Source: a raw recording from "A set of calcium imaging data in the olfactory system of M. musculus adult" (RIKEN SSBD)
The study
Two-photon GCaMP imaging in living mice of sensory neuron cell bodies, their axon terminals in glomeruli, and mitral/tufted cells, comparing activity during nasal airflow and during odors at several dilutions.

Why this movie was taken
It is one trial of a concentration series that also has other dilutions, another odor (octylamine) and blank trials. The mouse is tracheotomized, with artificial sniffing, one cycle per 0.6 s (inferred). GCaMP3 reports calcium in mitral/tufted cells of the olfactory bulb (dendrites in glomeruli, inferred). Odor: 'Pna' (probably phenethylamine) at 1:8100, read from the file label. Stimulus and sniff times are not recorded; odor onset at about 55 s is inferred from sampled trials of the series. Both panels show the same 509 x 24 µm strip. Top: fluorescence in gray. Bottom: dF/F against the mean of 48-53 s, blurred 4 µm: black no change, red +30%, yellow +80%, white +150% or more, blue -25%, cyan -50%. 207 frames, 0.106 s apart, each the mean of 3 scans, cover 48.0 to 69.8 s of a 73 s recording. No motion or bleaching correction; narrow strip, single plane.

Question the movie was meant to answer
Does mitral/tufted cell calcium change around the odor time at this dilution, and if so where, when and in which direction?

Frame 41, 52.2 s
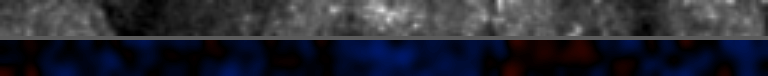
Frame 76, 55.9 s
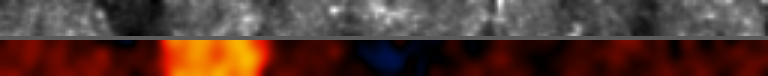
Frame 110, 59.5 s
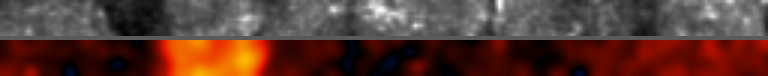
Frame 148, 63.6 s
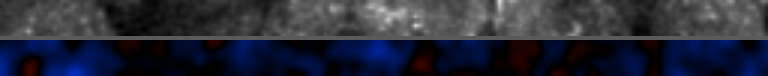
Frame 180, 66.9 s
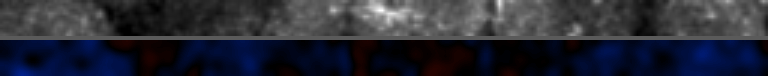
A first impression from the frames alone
A glomerulus almost silent to airflow is driven strongly and for seconds at 1:8100, apparently without the usual loss of response with dilution. GCaMP3 was flat here before odor (about 2% sniff rhythm). It rose about 33% in two frames, peaked near 55-60%, stayed raised for about 6.5 s and ended within about 1 s (frames and kymograph). The notes report that the response is no weaker than at 1:100 and 1:300. That suggests a very sensitive receptor already near saturation, indicator saturation, or stronger inhibition at high dose. Some amine-sensing TAAR receptors are known to be extremely sensitive, so a TAAR glomerulus is a plausible guess if 'Pna' is phenethylamine.

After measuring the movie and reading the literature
Odor patch responds equally across 81-fold nominal dilution
In one mouse, one small patch of the smell-processing centre answered an odor labelled 1:8100 at least as strongly, and at the same moment of each artificial sniff, as the odor labelled 1:100 (one trial each), possibly because its receptor is already fully driven, although it was not tested whether the delivered odor really became weaker.

What could not be tested comes first: the delivered concentration, a blank after the strong trials, repeats, and intermediate or weaker doses. One further movie was refused. The claim concerns one patch in one mouse, with one trial per dose.

The response itself is real. At 1:8100 a 60 µm patch brightens sharply at 55.23 s, stays raised 6.4 s, peaks at 0.60, and ripples with each 0.6 s sniff. There is no shift in x or y and no repeated frames in any of the five movies. Averaging and blur cannot create a patch that is absent from the blank. It appears in 3 of 3 Pna trials and in 0 of 2 controls: blank 0.023, octylamine -0.014, although octylamine has a brief 0.113 peak.

Means are 0.340, 0.382 and 0.418 from strong to weak nominal dose. The weakest dose beats 1:100 in 11 of 11 sniff cycles, but cycles are not independent repeats. With display black removed, 1:300 and 1:8100 tie. 'No weaker' holds for these trials; a graded inverse curve does not. Aligned to airflow, onset falls at 0.37-0.39 s in all three trials, and the rhythm advances 28-39 degrees.

The patch is not almost silent to airflow. The color panel keeps the detector offset, hiding rhythm in a dim region. Without display black it is 0.047-0.085, and subtracting the dark gap leaves 0.048-0.095 in 5 of 5 trials.

The best explanation, at about 50%, is a high-affinity glomerulus at its ceiling. The nearest paper opened, PMC6056506, gives TAAR4 glomeruli a phenylethylamine EC50 of 1.4e-11 M; by my arithmetic 1:8100 may exceed it. TAAR identity is a guess, as is odor identity. Inhibition, common in sensitive M/T glomeruli, could trim the strong-dose response. Indicator saturation is unlikely as main cause, since ripples persist and other regions reach 0.81.

The serious rival, at about 33%, is that odor did not fall 81-fold. File numbers suggest strong trials ran first. Outside the patch, 129 of 159 responding bins were no weaker at 1:8100 than at 1:100, which one saturated receptor does not explain. Against it, the pattern outside the patch correlates only 0.70-0.81 between doses, and baselines are flat.

The likely source, Iwata et al. 2017 (citation; the match is inference), was not readable and probably plots this series. What remains is a modest new case of known behavior. A blank after the series, randomized order, measured vapor and weaker doses would settle the cause.

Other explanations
1. Delivered odor does not fall 81-fold (carry-over in tubing or nose, adsorption of a sticky amine, mislabelling): about 33%, raised. For: file numbers 29, 30, 33 suggest strong-to-weak order (inferred); 129 of 159 responding bins outside the patch do not weaken; the right-hand odor-end burst is 0.49, 0.38, 0.47 at 1:8100, 1:300, 1:100. The blank (23) was numbered before the Pna trials and cannot test carry-over. Against: flat baseline and sharp onset; patch/mid-strip brightness 0.31-0.36 in the Pna trials against 0.34-0.38 in the two earlier trials; these speak against standing odor, not against odor released with the valve. Excluding the patch, the spatial correlation between doses is 0.70-0.81; the 0.94-0.98 for the full strip was carried by the patch, so 'the whole strip is alike' is weaker than I first wrote.
2. Bulb gain control alone keeps the output flat: about 12%, and a likely contributor. For: weak dose dependence of M/T output and falling responses at high dose in print; left glomerulus 0.089 at 1:8100, 0.003 at 1:100. Against: blank drift there is 0.029; no inhibition measured.
3. GCaMP3 saturation as main cause: about 5%. Against: peak-to-trough ripples of about 0.25-0.3 persist, and the octylamine region reaches 0.81. Compression at peaks is not excluded.
4. Motion, light artefact or splice: under 1%. No x shift or repeated frames in 5 of 5 movies, no y shift in 5 of 5.

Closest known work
Nearest: PMC6056506 (opened in passages): TAAR glomeruli are the most sensitive amine glomeruli in the dorsal bulb; phenylethylamine EC50 1.4e-11 M (TAAR4). Same: amine-responsive, apparently very sensitive glomerulus. Differs: all glomeruli carry GCaMP3 (OMP-GCaMP3, sensory input), labelled TAARs, awake mice; here M/T cells, unlabelled, odor identity inferred.
PMC11908152 (opened in passages): nearly half of two-photon M/T glomeruli rise then fall with dose, more so in sensitive ones; explained by inhibition. Same: M/T output not growing with dose. Differs: other odors, GCaMP6f, repeats, many glomeruli.
PMC5517565 (opened in passages): M/T output falls 51% while input falls 88% from 11 to 0.12% vapor. Same: output flatter than input would suggest. Differs: here no fall over a nominal 81-fold; other odors and sensors.
PMC7378796 (opened in passages): airflow-locked activity; cites Iwata 2017. Differs: no dose series in the passages read.
Iwata et al. 2017: not available, not opened.
Left as new: only one amine-responsive M/T patch with unchanged onset phase over three nominal doses, which the unread source paper may already plot.

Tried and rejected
Clock latency: 1:100 begins 0.12 s later than 1:8100, but this vanishes when aligned to the airflow rhythm.
Near-silence to airflow: rejected as stated; the rhythm survives removal of display black and of the dark gap's signal. Scatter from bright neighbors is only partly controlled.
Clean inverse dose order: 11 of 11 cycles on the color panel, but 1:8100 ties 1:300 on the gray panel.
Whole-strip similarity as evidence for unchanged delivery: the correlation drops from 0.94-0.98 to 0.70-0.81 without the patch. Outside the patch the blank and octylamine correlate negatively (-0.71, -0.44).
Another movie: number 34 could not be opened; the intermediate numbers were not offered.
Processing: each frame averages 3 scans, the map is blurred 4 µm, and I averaged 3 x 3 display pixels and strip height. These cannot create an odor-gated, sniff-locked patch absent from the blank, but 0.106 s sampling limits onset and phase precision, blur softens edges, the baseline window shapes dF/F, and kept offset shrinks dF/F in the dim patch. The excerpt starts at 48 s, so earlier activity is unseen.
First color decoding used wrong stops; replaced after reading the palette. A check stopped before the blank; a check completed it. The blank's display black could not be calibrated. The true detector offset is unknown, so mean dF/F at 1:8100 is only bracketed (about 0.4 to 1.35).

